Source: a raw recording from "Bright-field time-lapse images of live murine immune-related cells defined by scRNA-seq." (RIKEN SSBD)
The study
Single live mouse cells were filmed in bright field, then isolated by an automated cell picker and profiled by single-cell RNA sequencing, which gave each cell its type. One set covers three cell lines (T cell, leukemia, hematopoietic progenitor), apparently imaged as a mixture (inferred from the file name); another covers primary blood CD4+ T, CD8+ T and B cells.

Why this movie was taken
It is one of many recordings in a collection linking a live cell's appearance to its sequenced type; it was not chosen for any event and may be uneventful. This cell was typed as the leukemia line. Single panel, greyscale transmitted light, one focal plane, Nikon Ti2-E, 20x objective; brightness is optical contrast and depends on focus, with no reporter. 30 frames, 1 min apart, 0 to 29 min. Field 32 x 32 µm, enlarged 4x to 0.08 µm per pixel, so fine detail is limited. The crop appears re-centred on the cell, so travel cannot be measured. Any other cell in view is of unknown type. No treatment is recorded; medium, temperature and substrate are unknown.

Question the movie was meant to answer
What do the shape, outline and visible texture of this cell look like over 29 min, and do they change?

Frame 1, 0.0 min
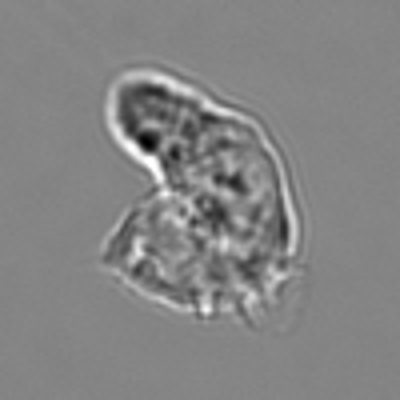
The subject is a living mouse leukemia-line cell, typed by sequencing after filming. Cells of this kind have a large nucleus, a cytoplasm packed with mitochondria, vesicles and granules, and a thin actin-myosin cortex under the membrane. In other leukocytes, actin polymerisation pushes out flat lamellae while cortical myosin contraction rounds up or retracts other regions, so the outline reads out the balance between the two. Nothing is labelled or known to be added; the recording asks how shape and texture behave over half an hour before picking.

The cell is already far from a resting sphere. It is polarised and about 23 µm long, with a blunt lobe at one end whose strong, smooth rim suggests a thick, rounded body. A very faint straight line runs away from the lobe's tip, probably a retraction fibre or membrane tether. A sharp notch separates that lobe from a broader, flatter part with angular corners, and faint, fringe-like membrane extends beyond its margin, probably a thin lamella or ruffles on the substrate. That asymmetry suggests an adherent cell with an active cortex, with the fibre hinting that the lobe is the rear, though one frame cannot show travel. Dark and pale granules, probably vesicles or lipid droplets, crowd the interior; no nuclear border is clear. The notch could also mark two touching cells, but the texture runs continuously past it, favouring one bent cell.

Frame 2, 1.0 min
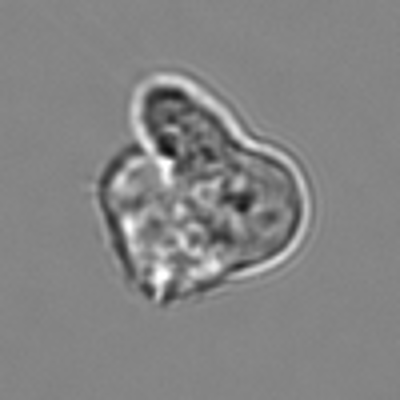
Within one minute the cell has pulled in its lower body and become more compact, its longest span falling from about 23 to about 19 µm. The fringed membrane has gone and the margin on that side is now a smooth, rounded bulge. Loss of the fringe within a minute fits a short-lived lamella or ruffle being retracted, probably as actin assembly there slackened and cortical myosin tension took over.

Opposite the bulge, the flatter part has swelled up against the blunt lobe and filled most of the notch, while the rest of the lower body tapers to a point, possibly a last attachment. Its dark rim against the bright rim elsewhere suggests different thickness or height, though focus contributes. The lobe persists, and a new concavity marks its junction with the bulge. Its dark granule and the dark cluster in the body keep roughly the same arrangement, so the edge is remodelling faster than these contents are rearranging, which weakly supports one cell.

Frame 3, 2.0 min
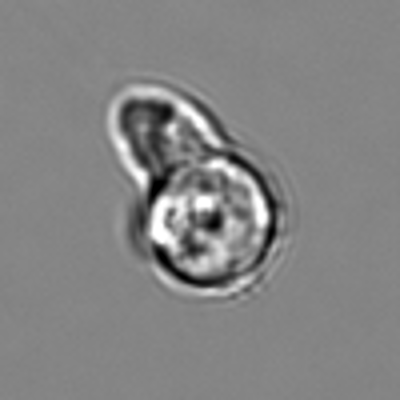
The cell's lower body has rounded up, its width falling from about 16 to about 10 µm in a minute. The angular flank, the smooth bulge and the tapered tip have all gone, so if the tip was an attachment, it has let go. Cortical actomyosin tension, with weakening adhesion, probably drove this. Since volume is unlikely to fall so fast, the body has presumably thickened, which fits its new strong dark rim and bright interior, though a focus shift could contribute.

The lobe has not rounded with it and remains a blunt projection about 7 µm wide, so contraction is regional. A faint crescent beside the body may be residual thin membrane or an out-of-focus bleb.

The contents have now rearranged too, and earlier granules cannot be matched reliably. The body's outline also curves partly across the junction with the lobe. That weakens my one-cell argument: a constricted neck, a rounded body overlapping its own lobe, or two touching cells all remain possible.

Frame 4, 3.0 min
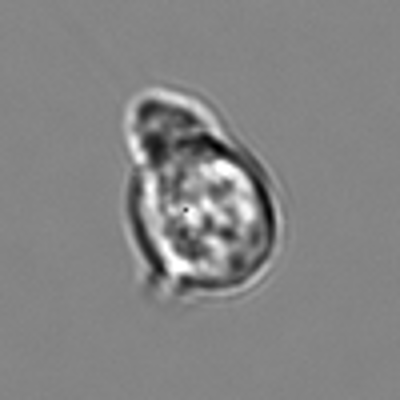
The cell is relaxing from its near-round state and redistributing its volume, with the body swelling as the lobe shortens. The body has gone from a circle about 10 µm across to an egg about 11.5 by 12.5 µm, while the lobe's exposed part has shrunk and the overall span has barely changed. Cytoplasm has probably moved from lobe to body as tension shifted between them, though the body sliding over the lobe would look similar.

The flank beside the old faint crescent has bulged out to about where it lay, so that crescent was perhaps thin membrane or a bleb that has since filled. At the body's far corner a small blurred tuft has appeared, probably a new ruffle or a fibre left attached to the substrate.

The dark line across the junction now covers only one side, and granular texture passes through on the other. This moderately favours one constricted cell over two, without settling it. Granules have again shuffled beyond matching, so flow or a focus change could explain the new texture.

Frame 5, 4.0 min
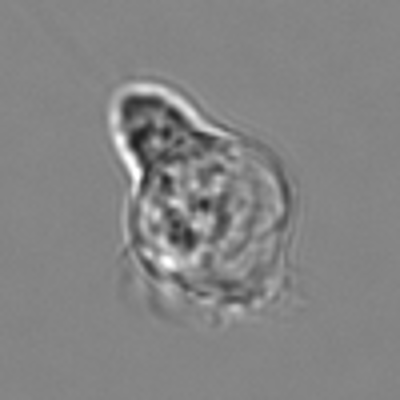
The cell has switched from contraction back to spreading. Its body has widened to about 13 by 14 µm and its overall span has grown from roughly 18 to 21 µm. The body's heavy dark rim and bright interior have faded while the lobe keeps its strong rim, so the body has probably flattened, though focus may contribute. Because lobe and body now both look larger, flattening explains the growth better than my earlier idea of cytoplasm moving from lobe to body.

The margin opposite the lobe has become frayed, with faint membrane where there was mainly one small tuft. This suggests renewed actin-driven ruffling there, making the tuft more likely an early ruffle than a fibre. Granules crowd the lobe and adjoining body, leaving a smoother, curved-lined sector on one flank, perhaps thin folded cytoplasm or part of the nucleus. This resembles a leukocyte with a ruffled front and a uropod, but direction of travel is unknown.

The dark junction line has gone and granules run continuously through a broad neck, strengthening the one-cell reading.

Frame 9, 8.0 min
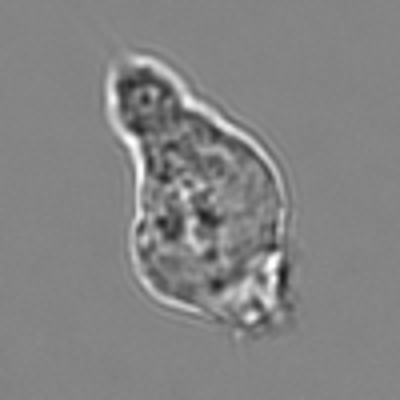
The cell has settled into a polarised, elongated state, keeping its ruffles and blunt lobe at opposite ends while its flanks remodel from minute to minute. Its length, ruffles included, has grown from about 21 to 25 µm. Spiky or folded membrane recurs opposite the lobe, spreading across a broad front at 6 min and concentrated in one thick corner patch by 8 min, probably where actin-driven ruffling is strongest.

Smooth, granule-poor bulges appear on one flank at 5 min and beside the lobe at 6 to 7 min, and each is absorbed within one or two minutes. They could be blebs or brief lateral lamellae, with cortical tension then restoring the outline.

The faint straight line present since the start still trails from the lobe, probably a retraction fibre or tether. It has followed the lobe through one round of contraction and re-spreading, which supports the lobe being a uropod-like rear, though travel cannot be measured. Paired dark clusters around a pale streak stay central from 5 to 8 min, so the deeper contents are steadier than the earlier reshuffling suggested. Continuous texture through the neck further favours one cell.

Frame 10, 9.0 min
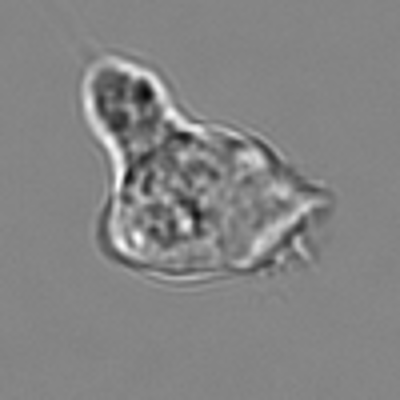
The cell is reshaping its ruffled end and broadening, while its lobe stays in place as the opposite pole. The compact ruffle patch has opened into a straight, ridge-like edge ending in a pointed corner. The body has changed from an oval about 12 µm across to a wedge about 18 µm across, while the cell's longest span has shortened only slightly, from about 25 to 24 µm. Probably actin assembly has shifted sideways along the front, pulling the body into a fan and swinging the front about 30° relative to the lobe.

The ridge is probably a ruffle folded upward. The short spikes beyond it could be filopodia or retraction fibres left as that margin drew back; one frame cannot separate them.

The lobe now stands out more, holds distinct round dark inclusions, probably vesicles or droplets, and still trails its thin line, consistent with an attached rear. Granules remain concentrated in the lobe and nearby body, leaving smoother cytoplasm behind the ridge, and the central dark clusters and pale spot roughly persist, so the cell's internal polarity has survived the reshaping.

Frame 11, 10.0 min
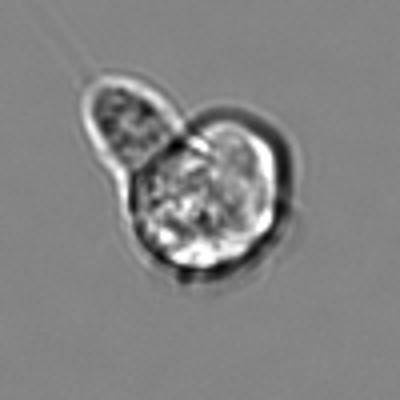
The cell has collapsed its ruffled front and rounded up again, repeating the contraction of the first two minutes. The wedge-shaped body, about 18 µm across, is now nearly circular at about 13 µm, and the ridge, pointed corner and spikes have gone. Front actin assembly probably gave way to cortical actomyosin tension as adhesion loosened. The body regains a dark rim and bright interior while the lobe keeps its bright rim and the fibre beyond it stays distinct. The change therefore belongs mainly to the body, which has probably thickened or lifted. A small knob and blurred tufts on the old front's side may be folded membrane or retraction fibres.

The lobe again resists rounding and keeps its trailing line, so this pole is probably still anchored. Its distinct inclusions are now a finer mottle, through movement or focus.

The dark junction line has returned, with the lobe's edge appearing to run along and into the body's outline. This suggests the raised body partly overlaps its own lobe. The line comes and goes with body rounding, which fits one cell folding at its neck better than a fixed border between two cells.

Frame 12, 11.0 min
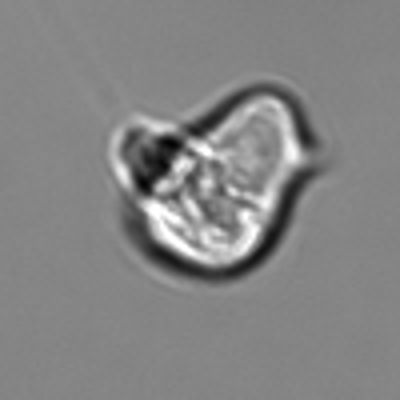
The cell is breaking out of its rounded state in a new direction, raising a broad, smooth bulge on the flank beside the lobe. The bulge, about 7 µm wide, keeps the strong dark rim of the contracted body, so it is probably thick and rounded rather than a flat lamella. Pressure from the contracted cortex could have pushed cytoplasm out where the cortex was weaker. Its smooth, granule-poor contents adjoin the granular part along a bright-and-dark line. The same side was already smoother at 10 min, so the bulge may instead hold part of the nucleus. A blurred point at its far corner is perhaps a small ruffle or an attachment.

The lobe no longer resists shortening: its exposed length has dropped from about 7 to 5 µm, and dark material has gathered at its base. It still carries the faint line, so it may remain tethered. Bright streaks now run between lobe and body, probably folds or stretched contents. A bright streak persists at the neck, but one cell versus two remains unresolved.

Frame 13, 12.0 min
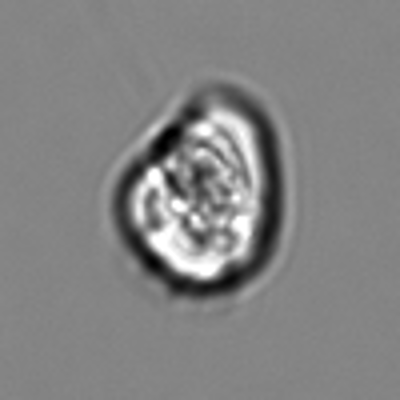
The cell has drawn both lobe and side bulge into one compact, teardrop-shaped body about 13 by 17 µm, the first time the lobe has not stood out as a separate pole. Whole-cortex contraction with loosened adhesion probably did this. A heavy dark rim now encloses almost the entire cell around a bright interior, consistent with a thick, rounded body, though focus contributes.

One flank is flattened around a short, very dark segment, probably where the lobe has been drawn in or under the body. The faint paired edges of the straight line still run up to this flank, so the tether has probably held although the lobe has shortened to nothing. The rear can therefore lose its shape without losing its anchorage.

The bulge's smooth interior has given way to curved parallel lines, possibly membrane folds or optical fringes, which weakens the nucleus idea. The enclosing outline favours one cell. Granules crowd the centre but cannot be matched to earlier ones.

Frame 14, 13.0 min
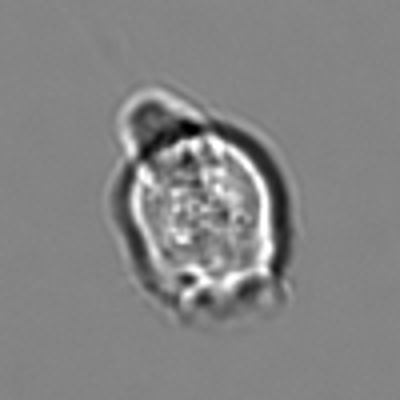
The cell has re-polarised within a minute, with a lobe and a ruffled margin back at opposite ends. A rounded lobe about 6 µm wide projects about 4 µm from the flank that was flattened and very dark at 12 min. The opposite margin has broken from a smooth rim into a lumpy, folded edge about 9 µm across, probably actin-driven ruffles. The axis matches the earlier one, and the faint line still runs to the lobe's tip. The rear pole has therefore probably kept its anchorage and its place through the contraction, and this is most likely the old lobe re-extending.

The lobe is smooth, with a bright rim around a dark interior, the reverse of the body, so it probably sits at a different height, perhaps lower and nearer the substrate. The dark line across its base could be the raised body's edge lying over the neck.

The body's glare has given way to fine, evenly spread granules, suggesting some flattening, though its rim is still heavy and dark and focus may contribute.

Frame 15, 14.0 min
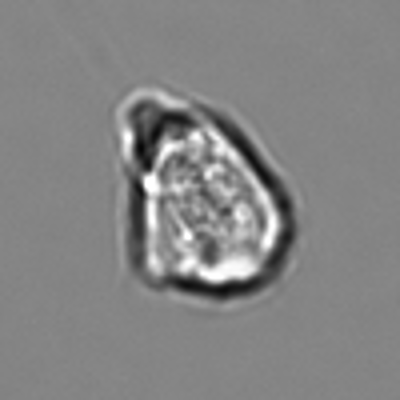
The cell has withdrawn its ruffled front while keeping the lobe, so the two ends are again behaving independently. The lumpy margin, about 9 µm wide a minute ago, is now a smooth arc with a heavy dark rim and a broad bright band inside. Actin assembly there probably gave way to cortical tension, drawing the folds into a thicker, rounded edge, though focus affects that brightness. A smooth dark oval about 2 µm long now lies just behind this edge. It could be a vacuole, or fluid engulfed as the ruffles folded back, but one frame cannot show that.

The body's flanks have straightened and narrow toward the lobe, giving a wedge that suggests tension along the axis, perhaps against an anchored lobe, with the faint line still beyond it. One flank now runs almost smoothly into the lobe, while the body's curved edge still crosses its base. That modestly favours one folded cell, without excluding overlap.

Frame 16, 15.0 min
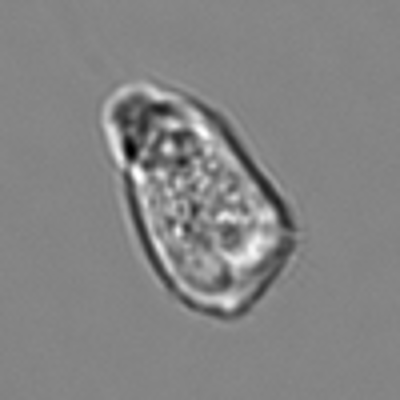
The cell is elongating again along its lobe-to-front axis. Its length has grown from about 18 to 20.5 µm while its width has dropped from about 13 to 11 µm, which suggests renewed protrusion with the flanks drawn inward. The dark rim has thinned, the glare has faded and the granules look crisper, so the body has probably flattened, though a focus change could do the same.

A bright, curved band like the one that lined the front at 14 min now lies 2–3 µm behind a new angular edge. The cell has probably pushed a thinner, granule-poor margin past its old thick border. A nick and a faint spike at one corner may be a small ruffle or retraction fibre. The dark 2 µm oval may persist behind the band. A smooth, larger oval beside it could be a vacuole, a membrane fold or part of the nucleus.

The body's curved edge across the lobe's base has broken up, with granules reaching into the neck and both flanks running nearly smoothly into the lobe. This again favours one folded cell, without excluding overlap.

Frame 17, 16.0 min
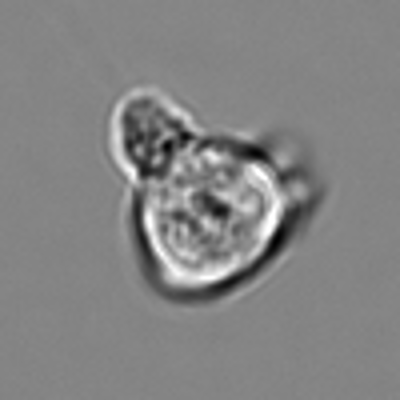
The cell has contracted its body again while the lobe stays extended, repeating the pattern of 2 and 10 min. The angular front and its thin margin have gone, and the elongated wedge is now a round body about 12 by 13 µm, so the overall span has dropped from about 20.5 to 18 µm. Cortical tension probably overcame adhesion at the front, and the renewed dark rim and bright inner band suggest a thicker body, though focus contributes.

Retraction is not uniform. Blurred folds about 5 µm across now project from the flank on the side of the nicked corner seen at 15 min, so that corner was probably an early ruffle, now lifted out of focus. They could also be membrane gathered up by the contraction.

The lobe, still trailing its faint line, is again sharply necked and packed with dark granules that end abruptly at its base. The body's rim is dark and the lobe's bright, so the two probably lie at different heights, and a raised body over the neck would make such an edge in one cell. Neither smooth oval is recognisable, so neither can be called a lasting vacuole.

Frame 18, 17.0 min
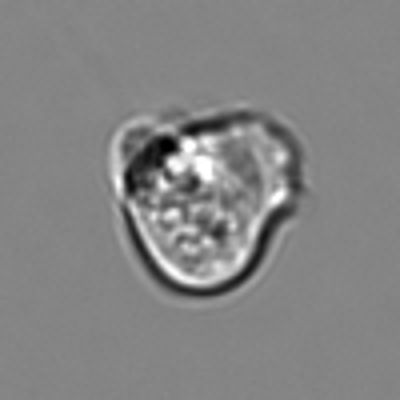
The cell is pulling its lobe in while the flank opposite the lobe's base fills out, much as it did after the contraction at 10 min. The lobe's exposed length has dropped from about 6 to 2–3 µm. The blurred folds have become a smooth-rimmed bulge about 8 µm across, so they were more likely an early protrusion than membrane merely gathered by contraction. Cortical tension around the lobe and body probably drove cytoplasm toward a weaker stretch of cortex, though actin assembly could also have built the bulge.

A faint curved line about 2 µm inside the bulge, near the body's former edge, may be the old margin or a fold. The neighbouring cytoplasm is smoother and granule-poor, while the granules lie mainly toward the lobe and far end.

Very dark material and intensely bright spots now crowd the lobe's base, resembling the streaks at 11 min. Compressed folds or packed vesicles are likely, with focus exaggerating the contrast. The body's curved edge crosses the remaining lobe, so folding and overlap both remain possible.

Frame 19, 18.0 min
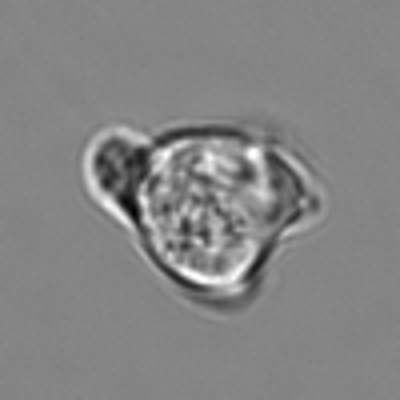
The cell is extending at two sides at once, pushing its lobe back out while the side bulge draws into a tapered protrusion. The lobe's exposed length has recovered from 2–3 to about 5 µm, the bulge now ends in a small knob, and the overall span has grown from about 16 to 19 µm. Pressure from the tensed, rounded body could refill the lobe, while the pointed tip suggests local actin assembly or a new attachment.

The bulge now has a bright rim and dark interior, as the lobe does, where it had the reverse a minute ago. It has probably thinned or changed height. Such optics can therefore arise in the cell's own protrusion and need not mark a second cell, although overlap at the lobe is not excluded.

The dark and bright patches at the lobe's base have largely dispersed as it extended, favouring compressed folds over packed vesicles. A blurred crescent beyond the old front may be a new ruffle or bleb.

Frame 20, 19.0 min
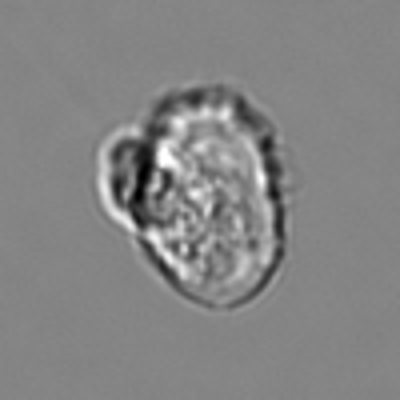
The cell has abandoned its tapered side protrusion and turned its long axis nearly across the lobe's direction. The protrusion, which reached about 3 µm beyond the body, has collapsed into a straight, beaded flank, so any attachment at its knob was brief. The beading is probably membrane folded up by cortical retraction.

The body has meanwhile lengthened from about 13 to 18 µm. Beside the lobe, a smooth edge has become a lumpy margin about 10 µm across, probably new actin-driven ruffles. The opposite end has filled out to about where the blurred crescent lay, as at 3 min, so that crescent was probably an early protrusion. Its thinner rim and lost glare suggest flattening, though focus may contribute.

The lobe has shortened from about 5 to 3.5 µm, and dense dark and bright patches have returned at its base, as at 11 and 17 min. This repeated link with shortening strengthens the compressed-fold reading, but overlap could produce it too.

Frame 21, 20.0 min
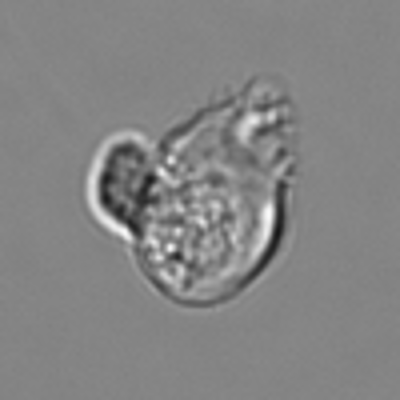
The cell has gathered its ruffling into one corner and spread a smooth fan of cytoplasm behind it. The lumpy margin beside the lobe has become a straight flank with a few tiny spikes, while folded membrane about 8 µm across now occupies the corner farther from the lobe. Actin assembly has probably shifted along the edge, and the spikes may be retraction fibres or filopodia left where it subsided. Because the patch includes part of the formerly beaded flank, that beading was perhaps early ruffling rather than only retraction folds.

Granules are largely confined to the lobe and rounded lower body, leaving the fan clear. This resembles 9 min and fits a thin, actin-rich front that excludes organelles. The heavy rim on the lower flank suggests that region stays thicker.

The lobe has re-extended from about 3.5 to 5 µm, and the dense patches at its base have again thinned. This repeated reversal favours compressed folds, although a broken dark line at the base leaves overlap possible.

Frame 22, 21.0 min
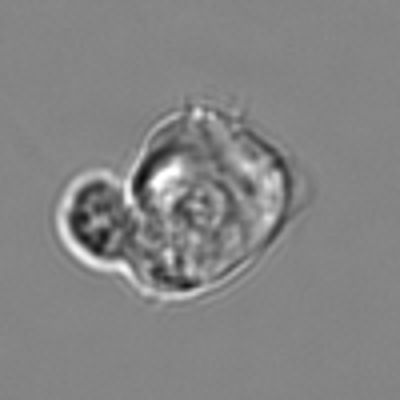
The cell has dissolved the ruffled corner it had just built and is pushing out smooth membrane elsewhere. The fan and its folded patch have drawn back into a rounded body about 13 by 15 µm, leaving bright specks and short spikes on that margin, probably residual folds or retraction fibres. So this front, like earlier ones, did not last.

The cell has also pivoted: the lobe has swung roughly 30° around the body in a minute while the faint line has kept its direction. The line now leaves the lobe's flank at an angle to the cell's axis. The tether has probably held while the cell turned about its rear.

Beside the lobe, a smooth, granule-poor rim now lies up to about 2 µm outside a heavy dark arc and bright band, which resembles the old thick border left behind a new edge at 15 min. It is probably a bleb or thin lamella. A faint triangular veil beyond the opposite flank may be another thin protrusion.

The lobe has lengthened slightly and rounded. The dark line at its base has gone, and its bright lower rim runs unbroken into the body's lower flank, which had a dark rim at 20 min. That favours one constricted cell. A new central ring about 4 µm across could be a vacuole, fold or part of the nucleus.

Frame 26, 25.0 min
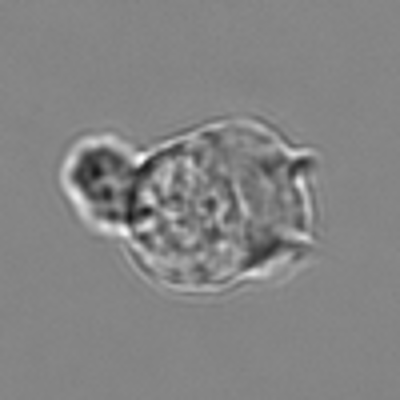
The cell has re-established its lobe-to-ruffle axis, and its front now cycles quickly. Ruffles form opposite the lobe by 22 min, where the faint veil lay at 21 min, so that veil was probably an early lamella. By 23 min they have withdrawn into an angular edge while a clear flap, a bleb or thin lamella, opens on a flank beside the lobe. A minute later the flap is gone and spiky ruffles are back at the former site. Actin assembly probably restarts there repeatedly because some polarity survives each collapse.

At 25 min two folded corners about 7 µm apart frame a smooth, straight edge. Granules stop at a curved boundary about 5 µm behind it, consistent with an actin-rich, organelle-poor front.

The lobe meanwhile narrows at its base, and a line crosses the whole junction from 23 min, pale at first and dark by 25. The pale version coincides with a weakening of the lobe's own rim at 23 min alone, so it probably reflects a brief change of height or focus. The later dark line fits a tight neck. The fibre at the lobe is still visible at 24 min but barely so at 25.

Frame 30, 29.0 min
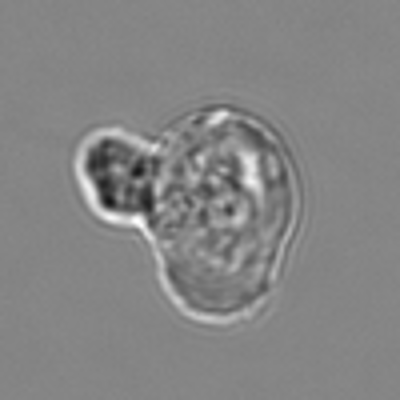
The cell ends the recording still remodelling, swinging its active margin away from the lobe-to-front axis. The two-cornered front has gone by 26 min, as the body lengthens obliquely. At 27 min the body has rounded, and spiky folds are back opposite the lobe. A minute later that margin is smooth, and a frilled veil about 7 µm wide, probably an actin-driven lamella, projects sideways instead. By 29 min a smooth, granule-poor bulge occupies its place. Cytoplasm has probably filled the lamella, though it could have retracted and a bleb replaced it. This weakens my 25 min claim of lasting front polarity: the old site recurs but is not fixed.

The lobe barely changes, so it is the steadier pole. Its lower rim runs unbroken into the body's flank from 26 min, and its junction line breaks into clumps, favouring one constricted cell. Its dark contents still stop abruptly at the neck, but another leukemia-line cell in this collection shows a similar edge a minute after granules run through its neck. Only traces of the fibre remain at the lobe, so whether it is still anchored is unclear.

Over 29 minutes, outline and texture change within single minutes, without division or lasting rounding.

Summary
In T cells, Rac-driven actin assembly extends the front, while Rho signalling, which promotes myosin contraction, is needed to detach the rear uropod (PMC2808253). This leukemia-line cell behaves like a polarised leukocyte that keeps one pole and repeatedly rebuilds the other. It starts spread at 0 min, about 23 µm long with fringed membrane, and rounds its body by 2 min, its projected area falling by more than a quarter. It re-spreads with ruffles opposite a blunt lobe from 4 to 9 min, reaching about 25 µm. At 10 min it contracts again, and at 12 min even the lobe is drawn into a teardrop outline. The lobe-to-ruffle axis returns at 13 min, but the body keeps a thick, dark-rimmed look until about 19 min. Later protrusions shift around the edge: a side protrusion at 17–18 min, a corner ruffle at 20 min, renewed fronts opposite the lobe at 22–25 and 27 min, and a sideways veil at 28 min that gives way to a bulge at 29 min.

The lobe is the steadier pole, probably a uropod-like rear. A faint straight fibre leads to it from the start, still reaches the flank when the lobe is withdrawn at 12 min, and keeps its direction as the lobe swings around the body by 21 min. It fades to traces after 24 min. Myosin, adhesion and actin were not imaged, so their roles are inferred. No division is seen.

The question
The movie answers the question partly. Shape and outline clearly change, often within a minute: a bent, angular cell at 0 min, an elongated one with ruffles at 8, a compact body with lobe and folds at 13, two-sided protrusion at 18, and a lobed, smoother oval at 29. The blunt lobe, except at 12 min, and a granular interior recur throughout.

Texture also changes, but less interpretably. The body is bright-rimmed and flatter-looking at 0, 4–9 and 21–29 min, and dark-rimmed at 2–3 and 10–19 min. The lobe's rim stays bright throughout most of this, so the body itself probably changes thickness or height, although focus also contributes, most clearly at 23 min. Granules cannot be tracked at this interval and no nucleus is clear. Travel cannot be measured.

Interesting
1. Body rounding recurs, at about 2, 10–12, 16–17, 21 and 27 min, with re-spreading between. Only the first involves a large loss of projected area; the later ones change it by roughly a tenth or less, so they are mainly changes of shape. This could reflect alternating contraction and adhesion or protrusion. I am confident that it repeats, but not that it is rhythmic. Faster, longer filming with F-actin and myosin reporters, plus myosin or Arp2/3 inhibition, would test it.

2. The lobe is probably a tethered rear rather than a second cell. Granular texture crosses the neck at several times, the lobe can vanish and return at the same place, and another leukemia-line cell in the collection carries the same dark, necked lobe with a straight trailing fibre. Touching cells elsewhere in the collection instead show two full outlines about 10 µm across. Lysosomes gather in the uropod of motile cells (PMC8184920), which could explain a granule-rich lobe, though these granules are unidentified. I favour one cell fairly strongly. Membrane, lysosome and nuclear dyes with z-stacks would decide, and the sequencing could be checked for doublet signatures.

3. Dense dark and bright patches gathered at the lobe's base when it shortened (11, 17, 19 min) and thinned when it re-extended (18, 20 min). They could be compressed membrane folds, a possible surface reserve. My confidence is low because the raised body overlapping its own lobe, or focus, could mimic them. Membrane dye with fast z-stacks would test this.

